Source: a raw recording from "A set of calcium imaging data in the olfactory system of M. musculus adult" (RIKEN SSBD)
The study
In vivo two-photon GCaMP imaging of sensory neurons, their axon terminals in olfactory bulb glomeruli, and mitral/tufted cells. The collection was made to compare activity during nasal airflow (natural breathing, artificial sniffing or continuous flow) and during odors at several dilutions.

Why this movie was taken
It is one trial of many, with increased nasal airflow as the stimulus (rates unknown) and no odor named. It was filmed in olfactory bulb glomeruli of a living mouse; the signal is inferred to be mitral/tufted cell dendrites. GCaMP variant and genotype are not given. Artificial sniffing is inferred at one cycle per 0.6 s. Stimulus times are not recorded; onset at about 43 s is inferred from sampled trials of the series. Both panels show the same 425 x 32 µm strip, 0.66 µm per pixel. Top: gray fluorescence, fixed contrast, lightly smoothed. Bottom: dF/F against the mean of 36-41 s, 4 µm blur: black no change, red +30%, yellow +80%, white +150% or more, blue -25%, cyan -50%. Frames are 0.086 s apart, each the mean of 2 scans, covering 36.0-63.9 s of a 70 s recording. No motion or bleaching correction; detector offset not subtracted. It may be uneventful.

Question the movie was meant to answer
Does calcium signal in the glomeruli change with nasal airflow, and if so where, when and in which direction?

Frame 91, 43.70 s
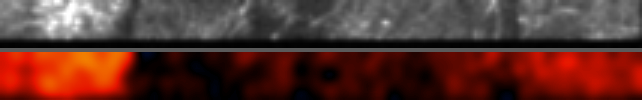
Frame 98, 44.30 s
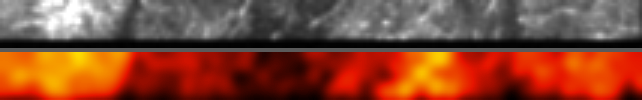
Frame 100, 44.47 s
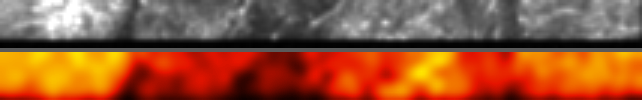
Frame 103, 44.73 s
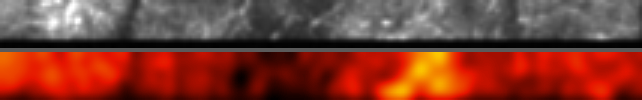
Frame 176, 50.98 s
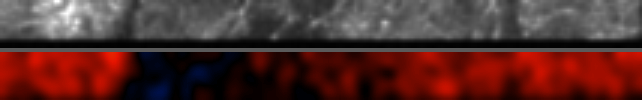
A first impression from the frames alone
Middle territory shows sustained calcium and slow surges that ignore the sniff clock. Seen: this territory holds near 60-65% at 44.22-44.73 s while the end glomerulus dips between volleys. It surges again near 46.4, 48.75 and 52.35 s, each surge outlasting a sniff. At 51.92 s it is clearly raised while the end glomerulus and far end are in a trough. The gaps between surges seem to lengthen, from roughly 2 to 3.6 s. Known: external tufted cells can burst intrinsically, and glomeruli can produce long-lasting depolarisations. Inference: steady airflow may switch these tufts into a slow, self-sustained burst mode that fades as drive weakens. Slow clearance alone would not produce new surges.

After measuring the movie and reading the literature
One bulb patch surges while neighbours follow sniffs
In one mouse, a 44 µm patch of olfactory bulb gave three irregular calcium surges during stronger nasal airflow while nearby areas pulsed with each artificial sniff, and it surged again in an odor trial, mostly late; whether the surges are really free of the sniff rhythm could not be settled.

The decisive tests could not be run: there is no image of this glomerulus's receptor axons, no calcium-independent channel and no continuous-flow trial. Sniff independence was tested and came out undecided: three airflow surges are too few (R=0.43; significance would need 0.94), and the six most secure surges of both movies lean to one phase (R=0.61, p=0.11).

What is seen is narrower. When nasal airflow rises, the end glomeruli jump at about 43.6 s and then pulse with each 0.6 s artificial sniff until about 56 s. A patch at 264-307 µm instead holds 59-65% at 44.2-44.7 s, then surges at 46.6, 48.9 and 52.35 s. These 3 of 6 sniff-averaged peaks exceed surrogates built from the patch's own baseline noise, even doubled, the first barely. A harsher surrogate, whose noise I judge inflated, passes 2 of 6, or none when doubled. The patch's slow power is ten times its sniff power, against 0.04 and 0.07 in the end glomeruli. Of twelve 35 µm windows, only this one surges more than once during airflow; no window does so in baseline.

The one other movie, benzaldehyde in the same field, shows the same outline. Support there is uneven: 0 of 4 peaks during the stimulus but 3 of 5 late ones (58-61 s) pass at 1.5 times baseline noise. Slow timing does not repeat between trials (r=0.02), which argues against a fixed stimulus waveform.

Averaging two scans and a 4 µm blur would not create a bounded patch, and the gray panel agrees. Lateral shifts are below a pixel and correction changes nothing; focus change has no control. My own filtering made false peaks at stimulus offset, and those were dropped.

The first reader was right about the surges. 'Ignores the sniff clock' is too strong, 'lengthening' rests on two gaps, and the patch is weakly related to its left neighbour, positively under airflow and inversely under odor. A mode special to airflow is not supported, since odor evokes surges too.

My best account, about even odds and untested, is burst generation within one glomerular compartment, permitted by drive and perhaps triggered by some sniffs. Occasional sniff triggering, irregular input to this glomerulus and shifting inhibition remain open. The nearest paper opened, PMC8059884, shows that some glomeruli receive tonic, non-respiratory drive while others follow breathing. What is left as new is discrete surges, six secure ones, in one patch of one field. The probable source paper (Iwata et al. 2017, cited) could not be read, so it may already plot this trace.

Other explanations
1. Surges triggered on some sniffs and not others (about 17%). For: six secure surges lean to about a third of a cycle after the left glomerulus (R=0.61, p=0.11). Against: airflow gaps are not whole cycles (3.8, 5.7), and the looser set shows no phase. Not excluded; overlaps with the lead account.
2. Slow or irregular receptor input to this glomerulus only (about 15%). For: tonic, non-respiratory glutamate drive in some glomeruli (PMC8059884). Against: no comparable surges in other windows. Input unseen.
3. Waxing and waning inhibition or feedback, including release from a neighbour (about 13%). For: inverse relation with the adjacent left region in the odor movie (-0.58). Against: that relation is positive in the airflow movie.
4. Motion, focus or processing artefact (about 4%). Lateral shift at the three airflow surges is 0.2 px or less, but 0.2-0.7 px at odor-trial events, mostly as a steady offset. Correction leaves traces unchanged. Axial motion has no control channel.
5. Slow clearance alone (about 1%): new rises follow troughs.

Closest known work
Nearest: PMC8059884 (opened, passages read): glutamate signals onto mitral/tufted dendrites in awake mice are tonic rather than respiratory for many glomerulus-odor pairs, while other glomeruli follow respiration. Same: neighbouring glomeruli differ in sniff coupling. Left as new: discrete surges seen as calcium, in one patch, under airflow without named odor.
PMC6597857 (opened): some mitral responses outlast receptor input, attributed to intrinsic or external tufted bursts. Differs: single inhalations of odor.
PMC8664379 (opened): spontaneous external tufted bursts in slices. Differs: no sniffing, no glomerular calcium.
PMC7378796 (opened): 67.5% of tufted and 17.8% of mitral cells locked to sniffing by calcium. Differs: inhalation-triggered averages, which would hide such surges.
PMC3610170 (opened): anesthetized glomeruli clearly sniff-locked; irregular awake activity predicted by sniffs. Differs: no such patch in the passages read.
PMC3432043 (opened): respiratory slow potentials. Differs: no such surges in the passages read.
PMC4254087 (not opened, abstract opening): mitral bursts lasting over 100 s. Differs: far slower.
Shirley et al. 2010 on all-or-none glomerular bursts (not opened; reference title).

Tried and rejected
Could the processing have made it? Frames are means of 2 scans, the colour panel has a 4 µm blur, and dF/F uses one early baseline. Blur cannot make a 44 µm bounded patch, and the gray panel shows the same trace, though both come from one detector. My 0.6 s averaging and detrending create false peaks at the stimulus-offset step (55.3-55.7 s, in several windows); the patch event at 55.6-55.7 s is dropped for that reason. The excerpt stops at 63.9 s, so late odor-trial surges are cut short.
Motion correction: trace unchanged. Saturation, repeated frames: none relevant. Neighbour fit alone reproduces peaks up to 6.8 only.
Withdrawn from the first version: 'more than ten SD' as a test, since it ignored neighbour variation; the odor trial as strong evidence against sniff phase, since its ten peaks included events inside noise; strict isolation from neighbours; airflow-specific mode; lengthening gaps.
In the odor movie slow-band SD is higher at 235 µm (6.0) than in the patch (about 4.5), from that region's large decaying response and late wave.

